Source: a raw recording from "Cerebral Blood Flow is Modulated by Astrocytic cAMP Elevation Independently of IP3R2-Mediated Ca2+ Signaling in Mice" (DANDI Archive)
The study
The authors ask whether a rise in cAMP in astrocytes, cells that wrap the brain's blood vessels, changes vessel diameter, and whether this needs calcium release through IP3R2. Mouse cortical astrocytes express bPAC, a bacterial enzyme that makes cAMP under blue light, delivered by AAV.

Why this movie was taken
It is one of many recordings of wild-type and IP3R2-knockout mice given the same light pulse, and was not chosen for what it shows. This mouse is an awake IP3R2 wild-type female, 15 weeks old, with astrocytic bPAC. Somatosensory cortex is seen from above with a one-photon macroscope. Albumin-mScarlet labels plasma, so surface vessels are bright; astrocytes, cAMP and calcium are not shown. Left: fluorescence. Right: smoothed change from the first 14 s, -5% (black) to +5% (white). Bright lines along both walls mean widening, dark lines narrowing; one of each means movement. Blue light is on from 14.2 to 15.2 s; its camera leak can dim all vessels then. The clip, an excerpt, runs 0 to 89.4 s in 150 frames, 0.6 s apart, each averaging three raw frames. Sideways shifts were corrected and broad brightness changes divided out. Background bleaching can slowly brighten vessels. Scale not recorded.

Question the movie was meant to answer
Does vessel diameter change after the blue-light pulse and, if so, in which vessels, in which direction and when?

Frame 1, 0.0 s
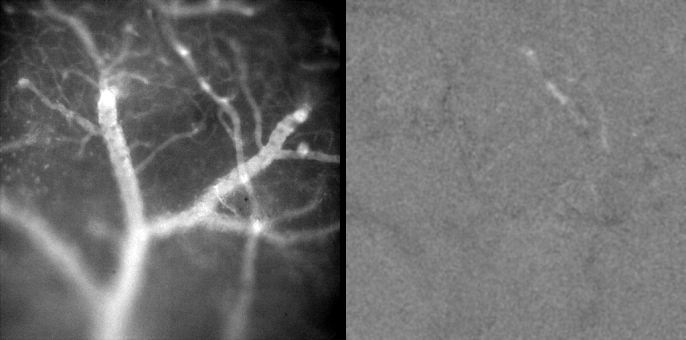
Blood in this awake mouse's somatosensory cortex runs through surface vessels whose plasma is filled with albumin-mScarlet. The wide trunk collecting several branches, fed by fine twigs, is probably a venous tree. The slimmer, smoother vessel that descends from the upper cortex and crosses one large branch is probably a pial arteriole, though shape alone cannot prove it. Arterioles carry a wrap of contractile smooth muscle that sets their calibre and so local blood flow; veins have little muscle and tend to change passively. Astrocyte endfeet surround vessels within the cortex and, with the glia limitans, lie close to those on the surface, where they can release signals that relax or constrict the muscle. The blue pulse at 14.2 s should drive bPAC to make cAMP inside astrocytes, testing whether that signal alone alters diameter; IP3R2 is intact here.

The pulse has not come yet, so this is resting tone. The presumed arteriole's middle stretch is as wide as its 14 s average, and the large vessels match theirs. Only short spots along the arteriole's upper part are a little brighter. Brightness in spots, without moving walls, could come from local plasma content or from small changes in depth, so it is not yet evidence of vasomotion. Any later response must exceed the baseline fluctuation that the next seconds reveal.

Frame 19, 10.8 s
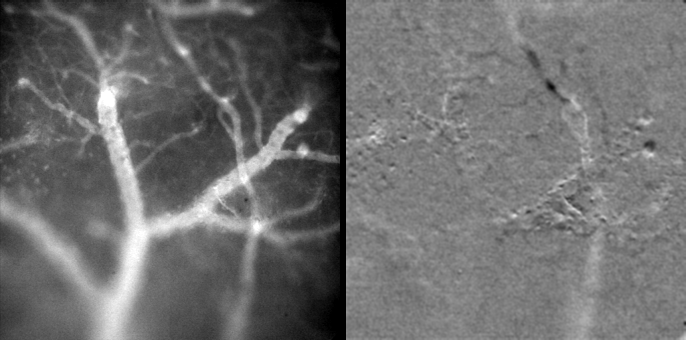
The arteriole is changing calibre on its own, before any light. Its middle stretch, a thick limb with a thin one looping beside it, was about 7% narrow at 1.2 s and about 4% wide at 4.2 s. At 6.6 to 7.2 s it constricted clearly, by about 11%, with both walls dark, and the parts on either side and a side branch dimmed with it. It relaxed within a second, narrowed slightly again near 9 s, and is now about 6% wider than its average, with bright lines on both walls. I call the part above the bend upstream and the part past the venous crossing downstream only as labels: flow direction is not visible, and the vessel is broader past the crossing, so blood may well enter there. The coordinated change fits smooth muscle vasomotion, perhaps tied to arousal or movement, and strengthens its identification as an arteriole. The large venous trunk shows no comparable wall change.

The short upstream spots do the opposite, brightening during constriction and darkening now, so their brightness does not report calibre; vessel displacement or shifting plasma and red-cell proportions may contribute. The paired bright and dark texture around the venous branch is tissue movement or refocusing.

No bPAC-driven cAMP is involved yet, so a brief constriction or dilation of this size after the pulse would not by itself show a response.

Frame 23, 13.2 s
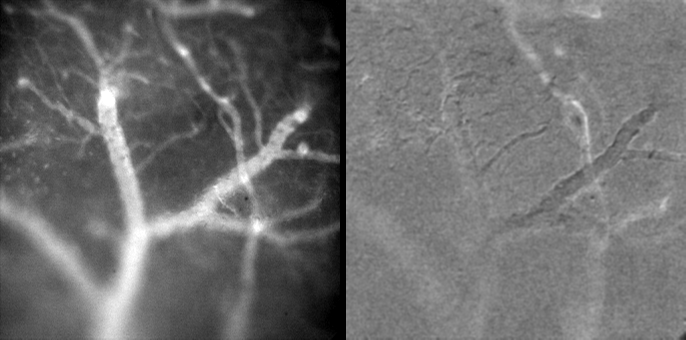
The arteriole dilates strongly before any light reaches the bPAC-expressing astrocytes, then begins to narrow again. From 10.8 to 12.0 s, bright lines strengthen along both walls of its looped middle stretch, which reaches about 13% above its average width, and its downstream part and side branch brighten too. This gradual, connected change fits smooth muscle relaxing further after the constriction near 7 s. By 13.2 s the loop has already fallen back to about 7% wide, so the spontaneous dilation has passed its peak.

At 13.2 s the pattern also switches within one frame. The large venous branch dims across its whole lumen with faint pale rims, and several small vessels gain dark outlines. Veins are unlikely to lose volume that fast, and the rims do not fit narrowing; brain movement that shifts focus is more likely, though a light artefact is possible. The arteriole's left wall also fades, so part of its apparent narrowing may come from that shift. Its dark upstream stretches vanish in the same step, so they probably reflect focus or movement more than plasma shifts.

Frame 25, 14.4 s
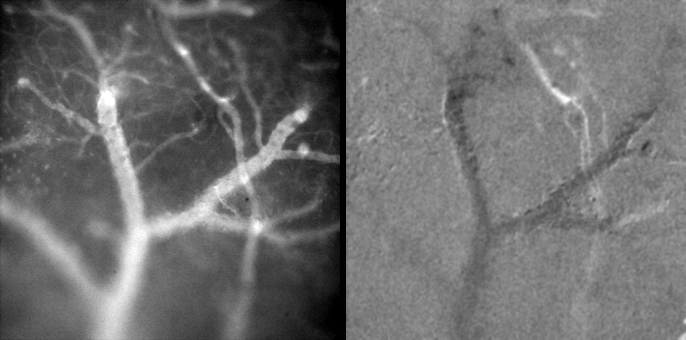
The arteriole is still wide as the blue light reaches the bPAC-expressing astrocytes, but it is past the peak of its spontaneous dilation. Its loop, about 13% above average width at 12.0 s, is only about 5 to 6% wide at 13.8 and 14.4 s. Bright lines return to both walls lower in the loop by 14.4 s, so the wall lost at 13.2 s had not constricted. The upstream stretch and the bend brighten strongly over the same frames, but the loop does not widen with them, so this is probably a shift in depth or position more than relaxation. bPAC can start making cAMP quickly, but a signal would still have to pass from astrocyte to muscle, so 0.2 s is probably too short for it to contribute.

The venous trunk and its large branch now dim across their lumens without paired dark walls. This coincides with the pulse and is most likely camera leak, not venous narrowing. The branch's earlier dimming had largely reversed by 13.8 s, before any light, which supports movement or refocusing over a light artefact for that event.

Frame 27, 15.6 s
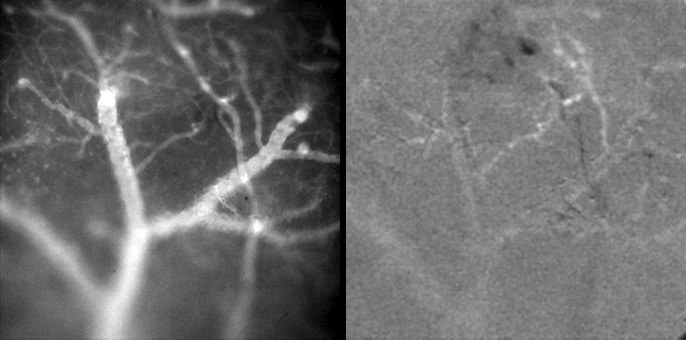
The arteriole loses its dilation and begins to narrow just as the blue light ends. At 15.0 s its loop was still about 5% wide and its right wall bright; by 15.6 s it is about 2% below its pre-light width, and a thin dark line lies along the loop's left side and on past the venous crossing. Smooth muscle is probably regaining tone. In the same step, small side vessels brighten, including a twig running to the venous trunk, and dark patches appear near the upstream arteriole, so brain movement or refocusing accompanies the change and may enlarge it. The light itself could have startled the mouse, or this may be another spontaneous swing like the one near 7 s; nothing seen here ties it to astrocytic cAMP.

The venous trunk and large branch lose their dimming as the pulse ends, supporting camera leak rather than venous narrowing. bPAC may already have raised cAMP, but no vascular response to it can yet be separated from spontaneous tone and movement.

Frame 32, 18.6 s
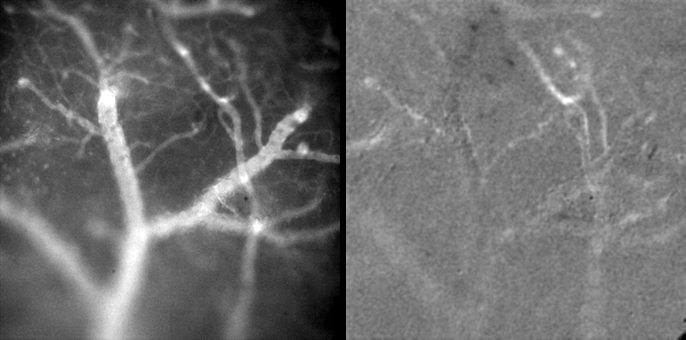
The arteriole constricts briefly, then dilates. At 16.2 s both walls of its loop are dark, its width is about 9% below the pre-light average and its downstream part dims, so the narrowing that began at 15.6 s has deepened. By 16.8 s this has reversed, and by 18.6 s both loop walls are bright, the loop is about 8% wide, the upstream stretch and bend are strongly bright, and the downstream part is brighter too. That connected sequence fits smooth muscle contracting and then relaxing.

The dilation comes 2 to 4 s after the pulse, when astrocytic cAMP could be acting, perhaps through a relaxing signal to muscle. In cultured neurons, bPAC's cAMP-gated currents peak about 1.2 s after a brief flash and half-decay in about 10 s (PMC8522238). But the vessel made a similar constriction and rebound near 7 s without light, and that rebound reached 13%, so cause remains open; persistence beyond that rebound would be stronger evidence.

The neighbouring small vessel and the twig to the venous trunk stay slightly bright, probably through filling or focus. The trunk's dark edge comes and goes on one side, suggesting movement rather than venous constriction.

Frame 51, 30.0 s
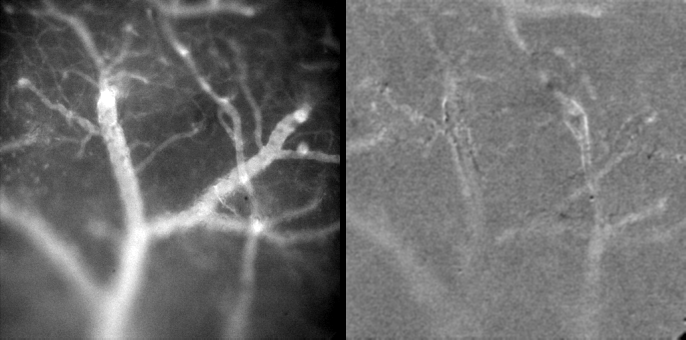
The arteriole stays dilated well beyond the pulse, so this is no longer just a brief rebound. Its loop holds about 7 to 12% above pre-light width from 18.6 to 26.4 s, falls back to near that width for about a frame at 27.0 and 28.8 s, and is about 10% wide again at 30.0 s. This fits smooth muscle in a mostly relaxed state for over 11 s, with brief lapses. Astrocytic cAMP could be driving it through a relaxing signal to muscle, but the width is no greater than the spontaneous peak at 12.0 s, so one trial cannot settle the cause.

At 30.0 s the stretch above the bend loses its brightness and a dark patch appears there, while the loop walls and downstream part stay bright. The neighbouring small vessel dims in the same step, as it did at 24.0 s before recovering, so refocusing is more likely than local constriction.

The upper venous trunk gains pale edges on both sides and is now about 3% wider than before light, after rising smoothly from about 13 s. That fits a vein filling passively as more blood arrives through the relaxed arteriole, though slow refocusing could add to it. Farther along the trunk the gain is smaller and more one-sided, and bleaching drift may explain the diffuse brightening of other large vessels.

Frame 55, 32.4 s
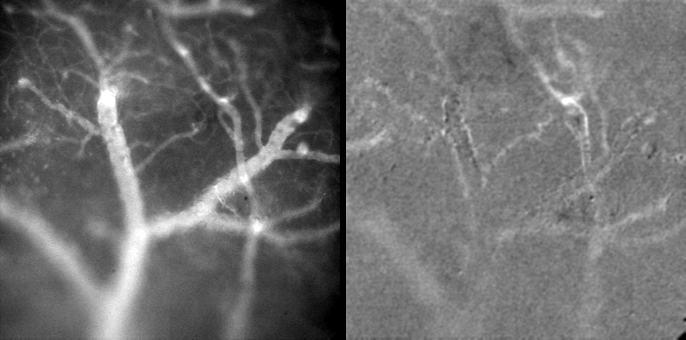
The arteriole is still dilated about 17 s after the pulse, so its smooth muscle remains more relaxed than its pre-light average. Its loop stays about 7 to 10% wide throughout, with bright lines along the walls, the right more strongly than the left, and without a clear progressive widening. The stretch above the bend regains its brightness within one frame, by 30.6 s, and is strong at 31.2 s. So quick a return supports refocusing, not local constriction, as the cause of its loss at 30.0 s. It also makes brightness there a poor measure of calibre; the loop walls are the better evidence.

The upper venous trunk keeps pale lines along both walls and is now nearly 4% wider than before light. Its change is slow and smooth where the arteriole's is quick, as expected of a compliant vein filling behind a relaxed arteriole, although the small size leaves room for a slow tissue shift. By 32.4 s the twig to the trunk is brighter along its length, and the neighbouring small vessel has brightened, faded and partly returned; a diffuse dark patch in the upper cortex suggests that focus contributes to those. Sustained astrocytic cAMP signalling remains possible, but unproven.

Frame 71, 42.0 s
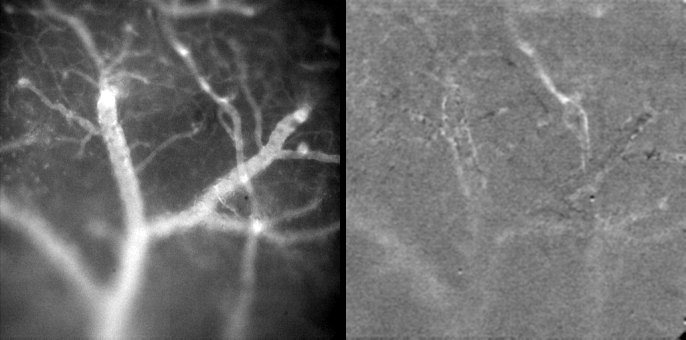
The arteriole reaches a second maximum, about 12% wide at 37.2 s, after which its long dilation becomes interrupted. By 37.2 s the upstream stretch, right loop wall, downstream part and side branch are all strongly bright, which fits smooth muscle relaxing along a connected length of vessel. At 38.4 s the loop is suddenly back near pre-light width, with dark edges just below the venous crossing; it widens to about 6% by 39.0 s, lapses again at 40.2 to 40.8 s, and is 7 to 9% wide by 41.4 to 42.0 s. The loop does not fall below its pre-light width in these lapses, so they interrupt the dilation more than end it, though the stretch below the crossing does narrow.

The lapses are shallower than the constrictions near 7 and 16 s, as if spontaneous vasomotion now rides on a relaxed baseline, whether cAMP or arousal set it.

The twig and neighbouring small vessel are faint at 37.2 s but brighter at 40.2 s, opposite to the arteriole, which argues against its inflow filling them. Focus is likelier. The upper venous trunk is at its widest, a little over 4% above pre-light width between about 35 and 39 s, with both walls pale, and eases to about 3% by 42.0 s, consistent with slow passive filling.

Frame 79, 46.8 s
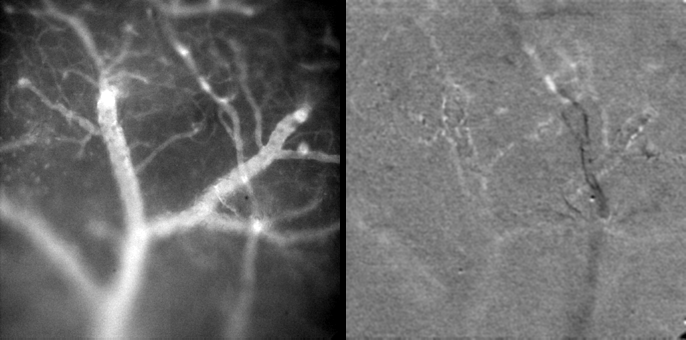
The arteriole contracts clearly, ending its dilated phase. Its loop is about 7% wide with a bright right wall at 43.8 s, fades to 2% by 45.0 s, and by 46.8 s has dark lines along both walls and is about 7% below pre-light width. The narrowing continues past the venous crossing, and the downstream part dims as well. At 45.0 s darkening already shows just below the crossing and in the far upstream part, while the loop is fading, so the contraction develops along the whole length together and no direction of spread can be made out.

About 31 s after the pulse, the smooth muscle now holds this length narrower than its pre-light average. Any cAMP-driven relaxation has faded or been overridden, probably by spontaneous or arousal-linked vasomotion.

A short upstream stretch stays bright, as it did during the constriction near 7 s, so its brightness again does not track the loop's calibre. The twig and neighbouring small vessel brighten as the arteriole narrows, again fitting a focus shift, perhaps from body movement accompanying constriction. The venous trunk shows no matching narrowing; it is still slightly wide and only slowly easing.

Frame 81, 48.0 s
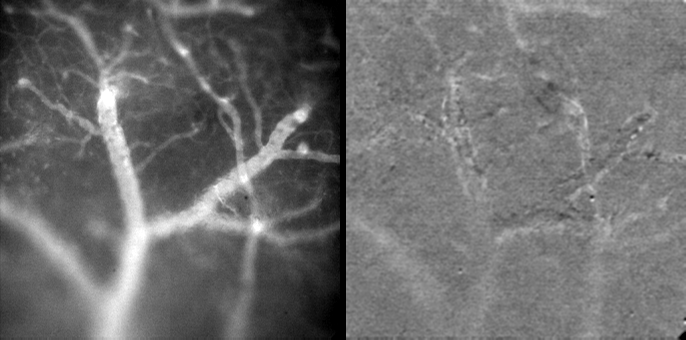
The arteriole reverses its contraction within about a second, so the narrowing at 46.8 s was brief. By 47.4 s the dark lines along the loop and below the venous crossing have gone, and the downstream part is back near its pre-light level. By 48.0 s the loop's right wall is bright, the downstream part is brighter, and the loop is about 7% wider than before light, as wide as at 43.8 s, although the left wall is weak. This fits another quick cycle of smooth muscle contraction and relaxation, like those near 7 and 16 s, and leaves open whether any cAMP-driven relaxation persists beneath it.

Movement probably exaggerates the speed. The neighbouring small vessel brightens along its length at 47.4 s and fades at 48.0 s, while the upstream stretch loses its brightness and a dark patch appears beside it. The upper venous trunk keeps pale edges on both sides and does not follow these fast swings; the branch's mixed pale and dark lines are movement.

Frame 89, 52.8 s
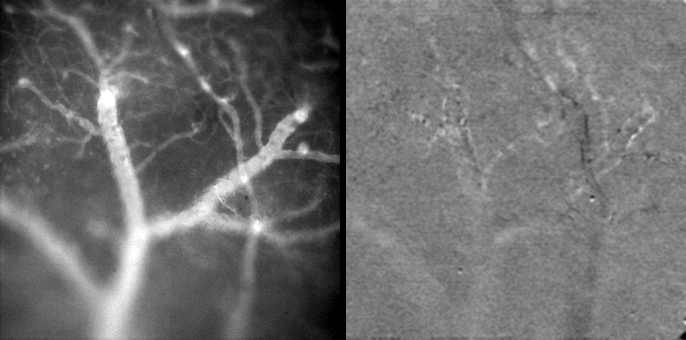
The arteriole swings between wide and narrow, ending about 7% narrower than its pre-light average. Both loop walls stay bright at 48.6 s, fade to about pre-light width by 49.2 to 49.8 s, with faint dark edges running past the venous crossing, then return to about 7% wide at 50.4 to 51.0 s. By 52.2 to 52.8 s dark lines follow the loop, though not evenly on both sides, and the downstream part dims, which supports real smooth muscle contraction.

These swings take only 2 to 3 s, faster than the 0.05 to 0.25 Hz usually taken as vasomotion in awake mouse cortex (PMC12361817), so not all such reversals need be muscle cycles. The upstream stretch alternates oppositely to the loop, and the neighbouring small vessel and twig brighten as it darkens, so tissue movement or refocusing probably exaggerates the changes.

About 37 s after the pulse, no steady dilation attributable to astrocytic cAMP remains visible. The venous trunk shows no matching narrowing; its slight widening is slowly fading.

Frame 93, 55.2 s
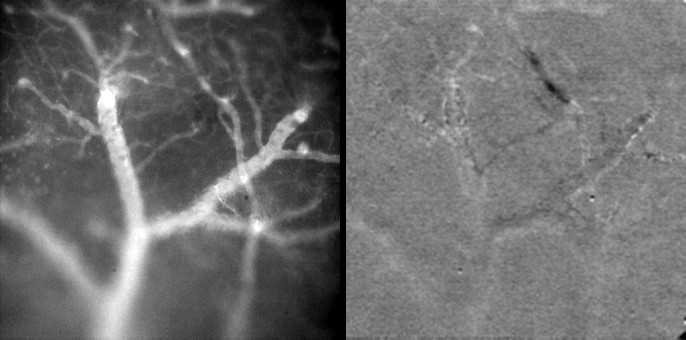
The arteriole relaxes, contracts again and then returns to about its pre-light calibre, all within 2.4 s. The dark loop lines of 52.8 s vanish by 53.4 s, return on both walls by 54.0 to 54.6 s with dimming downstream, when the loop is about 8% narrow, and give way at 55.2 s to faint bright walls without a measurable gain in width. The downstream part returns near its pre-light level in the same step. Agreement between loop and downstream part suggests real changes in smooth muscle tone, probably exaggerated by movement, since single-frame reversals are fast for muscle.

The upstream stretch dims most at 53.4 and 55.2 s, when the loop is not narrow. The loss sits in patches over its brightest spots, so refocusing or changing plasma content is likelier than constriction there. The twig to the venous trunk is dim at 54.0 to 54.6 s while the loop is narrow, so its earlier opposite swings were not a fixed rule. One-sided edges on the venous branch indicate movement, not a diameter change. Some 40 s after the pulse, nothing here points to sustained cAMP-driven dilation.

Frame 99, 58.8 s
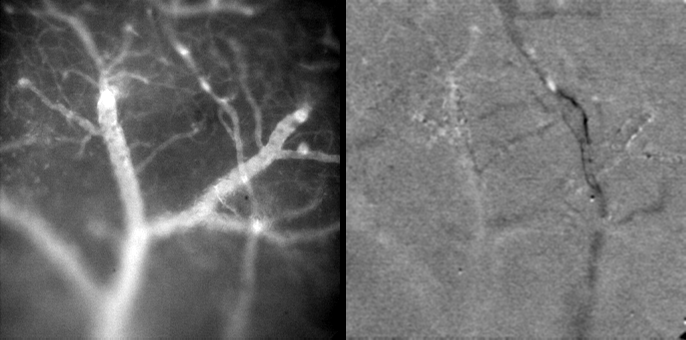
The arteriole contracts in steps, ending in a clear constriction along most of its visible length. Its loop is near pre-light width at 55.2 to 55.8 s, narrows at 56.4 to 57.0 s, largely recovers at 57.6 s, then dark lines return along both loop walls at 58.2 s and deepen sharply by 58.8 s, when the loop is about 11% narrow. The downstream part, side branch and far upstream stretch dim in the same steps, so smooth muscle is probably contracting along a connected length of vessel almost at once.

One short spot just above the bend brightens as the loop narrows, after being dark through 57.6 s. It did the same near 7 and 46.8 s, so the vessel probably shifts in focus there when it contracts, though redistributed plasma is possible.

The venous branch keeps one bright and one dark edge, and the trunk, whose earlier slight widening has mostly gone, does not narrow with the arteriole. About 44 s after the pulse, this constriction equals the pre-light one in depth, so spontaneous or arousal-linked tone explains it without astrocytic cAMP.

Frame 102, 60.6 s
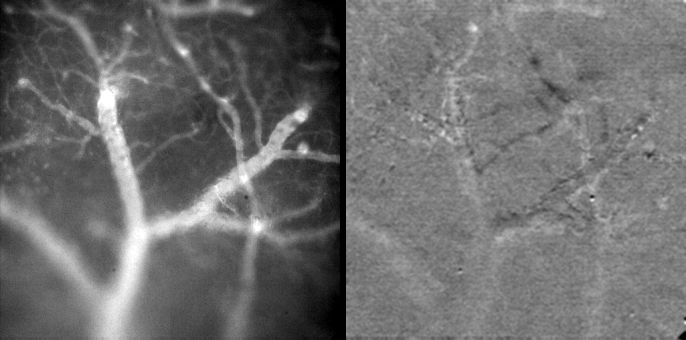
The arteriole releases its strong constriction and recovers to about its pre-light calibre or slightly wider. By 59.4 s the loop's paired dark lines are nearly gone, leaving a short remnant on the right wall, while the downstream part is still slightly dim. By 60.0 to 60.6 s both are faintly pale. This staged recovery fits smooth muscle relaxing, but losing most of the narrowing within 0.6 s is fast for muscle, so movement probably exaggerates it.

The upstream stretch darkens as the loop recovers, and its spot above the bend flips from bright to dark. This repeats the earlier opposite behaviour and favours refocusing over local constriction. From 60.0 s the neighbouring small vessel and the twig also look dim, and the venous branch shows a dark upper and a pale lower edge, so the tissue has probably shifted; venous narrowing is not shown.

About 45 s after the pulse, this quick rebound resembles the one seen before light and needs no astrocytic cAMP.

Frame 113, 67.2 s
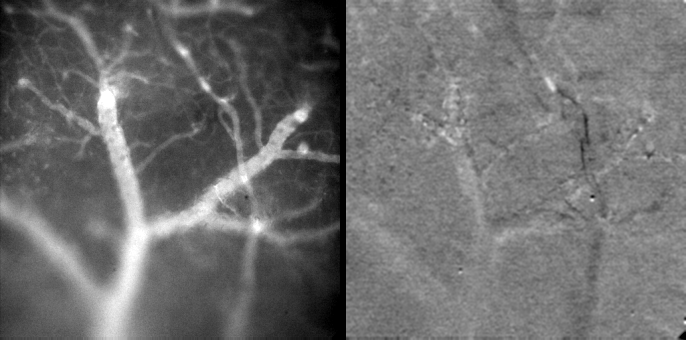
The arteriole keeps swinging between dilation and constriction and ends strongly narrowed. By 61.8 s its loop has bright lines on both walls and the downstream part is brighter, so the weak recovery at 60.6 s did grow into real widening. The loop stays wide, though less so, through 63.6 s. It is narrow at 64.8 s, wide again at 66.0 s, and by 67.2 s dark lines run from the bend through the loop as the downstream part dims. Smooth muscle tone is probably unstable, perhaps with arousal or movement, and the 1 to 2 s reversals are likely exaggerated by tissue shift.

The upstream spots darken whenever the loop is clearly wide and brighten when it narrows. So regular a link to tone makes random refocusing less likely than I argued; vessel displacement during contraction, or a changing plasma fraction, fits better.

The venous trunk and branch show mainly mixed or one-sided edges, without matching swings. About 52 s after the pulse, no sustained cAMP-driven dilation is evident.

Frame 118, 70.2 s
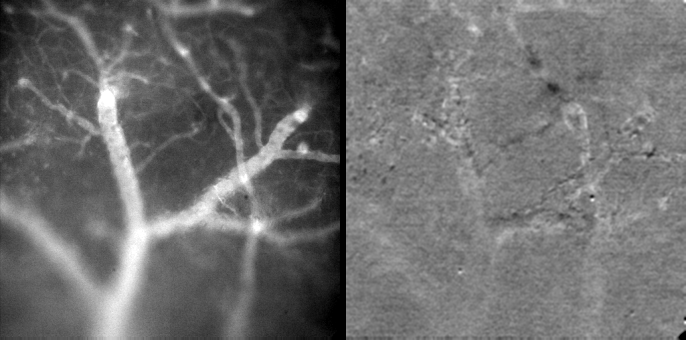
The arteriole releases its contraction, briefly tightens again, then dilates. Dark lines persist through the loop and the downstream part stays dim until 67.8 s, but by 68.4 s the loop is slightly pale. Paired dark walls return weakly at 69.0 s, then the loop widens slightly at 69.6 s and clearly at 70.2 s, with bright lines on both walls and faint brightening downstream. This fits smooth muscle tone still cycling, with tissue movement probably exaggerating the single-frame reversals.

The upstream spots are bright in each narrow phase and dark in the wide one, again suggesting displacement or a changing plasma fraction linked to tone. That link is not fixed, as my last note implied, because spots and loop were both bright from 18.6 to 26 s. The twig brightens at 67.8 s and is dark by 70.2 s, so extra arteriolar inflow is not filling it. The venous branch keeps one dark and one pale edge, indicating displacement.

About 55 s after the pulse, this new dilation has no clear timing link to astrocytic cAMP.

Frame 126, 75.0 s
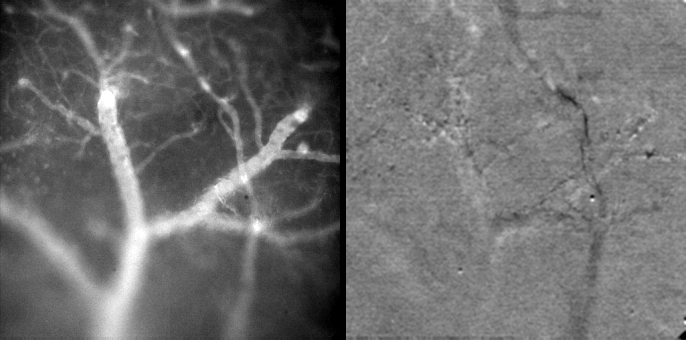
The arteriole dilates once more, then contracts abruptly and stays narrow for about 2 s. The loop's widening lapses at 70.8 s, returns by 72.0 s along both walls and downstream, and fades at 72.6 s. Dark lines follow at 73.2 s, when the loop drops from slightly wide to about 6% narrow within a single frame, and they hold or deepen slightly through 75.0 s, from the bend to beyond the venous crossing. The downstream part and the far upstream stretch dim in the same step as the loop. A change shared along the vessel and then held fits smooth muscle contraction, but the sudden onset, and darkening strongest on the loop's right wall, suggest that some sideways displacement adds to it.

The spot above the bend brightens as narrowing begins but is weaker at 75.0 s, when the loop is narrowest, so its brightness does not scale with tone. The venous branch keeps its one-sided edges and shows no matching constriction.

About 60 s after the pulse, the arteriole resembles its pre-light constriction; spontaneous or arousal-linked tone suffices, without a delayed astrocytic cAMP effect.

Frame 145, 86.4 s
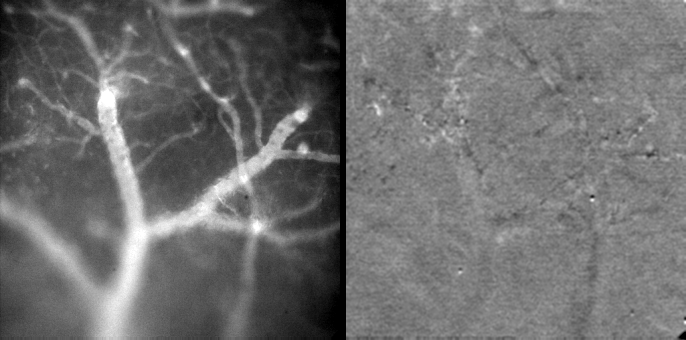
The arteriole keeps alternating between constriction and dilation, and ends with its loop near pre-light calibre. The constriction at 75.0 s has largely released in the loop by 76.8 s, returns with downstream dimming at 78.6 s, gives way to bright walls at 80.4 s, and the cycle repeats with narrowing at 82.8 s and widening at 84.6 s. At 86.4 s the loop is nearly neutral but the downstream part is dim again, so tone may be rising once more. The linked changes along the vessel suggest smooth muscle activity, though these swings are quick for muscle, and movement probably exaggerates them.

The bend stays dark from 76.8 to 82.8 s whether the loop is narrow or wide, so displacement or focus affects it, and it should not be counted as lasting constriction. The twig is dark at 80.4, 82.8 and 84.6 s, through both arteriolar phases, again arguing against inflow filling it. The venous branch keeps its one-sided edges.

More than 70 s after the pulse, the arteriole shows unstable tone, with no sustained change attributable to astrocytic cAMP.

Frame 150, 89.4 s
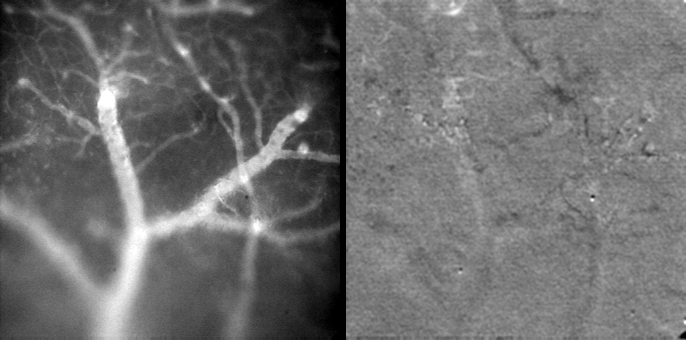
The arteriole contracts once more, holds narrow for about 2 s, and has only partly released when the clip ends. From 87.0 to 88.8 s dark lines run along the loop, strongest on its right wall, its width is 7 to 9% below the pre-light average, and the downstream part and side branch dim, so the dimming at 86.4 s was probably the start of this rise in smooth muscle tone. By 89.4 s the downstream part has mostly recovered and the dark lines have faded to a short remnant on the right wall, but the loop itself still measures about 7% narrow.

The spot above the bend is bright at 87.0 and 88.8 s but not at 87.6 s, though the loop is narrow throughout, which further weakens any link to tone. The venous trunk and branch show no matching constriction.

Across the clip, the arteriole's clearest change after the pulse is a dilation from about 18 to 44 s, interrupted by brief lapses, followed by repeated brief constrictions; the upper venous trunk widened slightly and slowly alongside it. Astrocytic cAMP may have produced or prolonged the dilation, but a spontaneous one just as large peaked before light, and one trial cannot exclude spontaneous or arousal-linked tone.

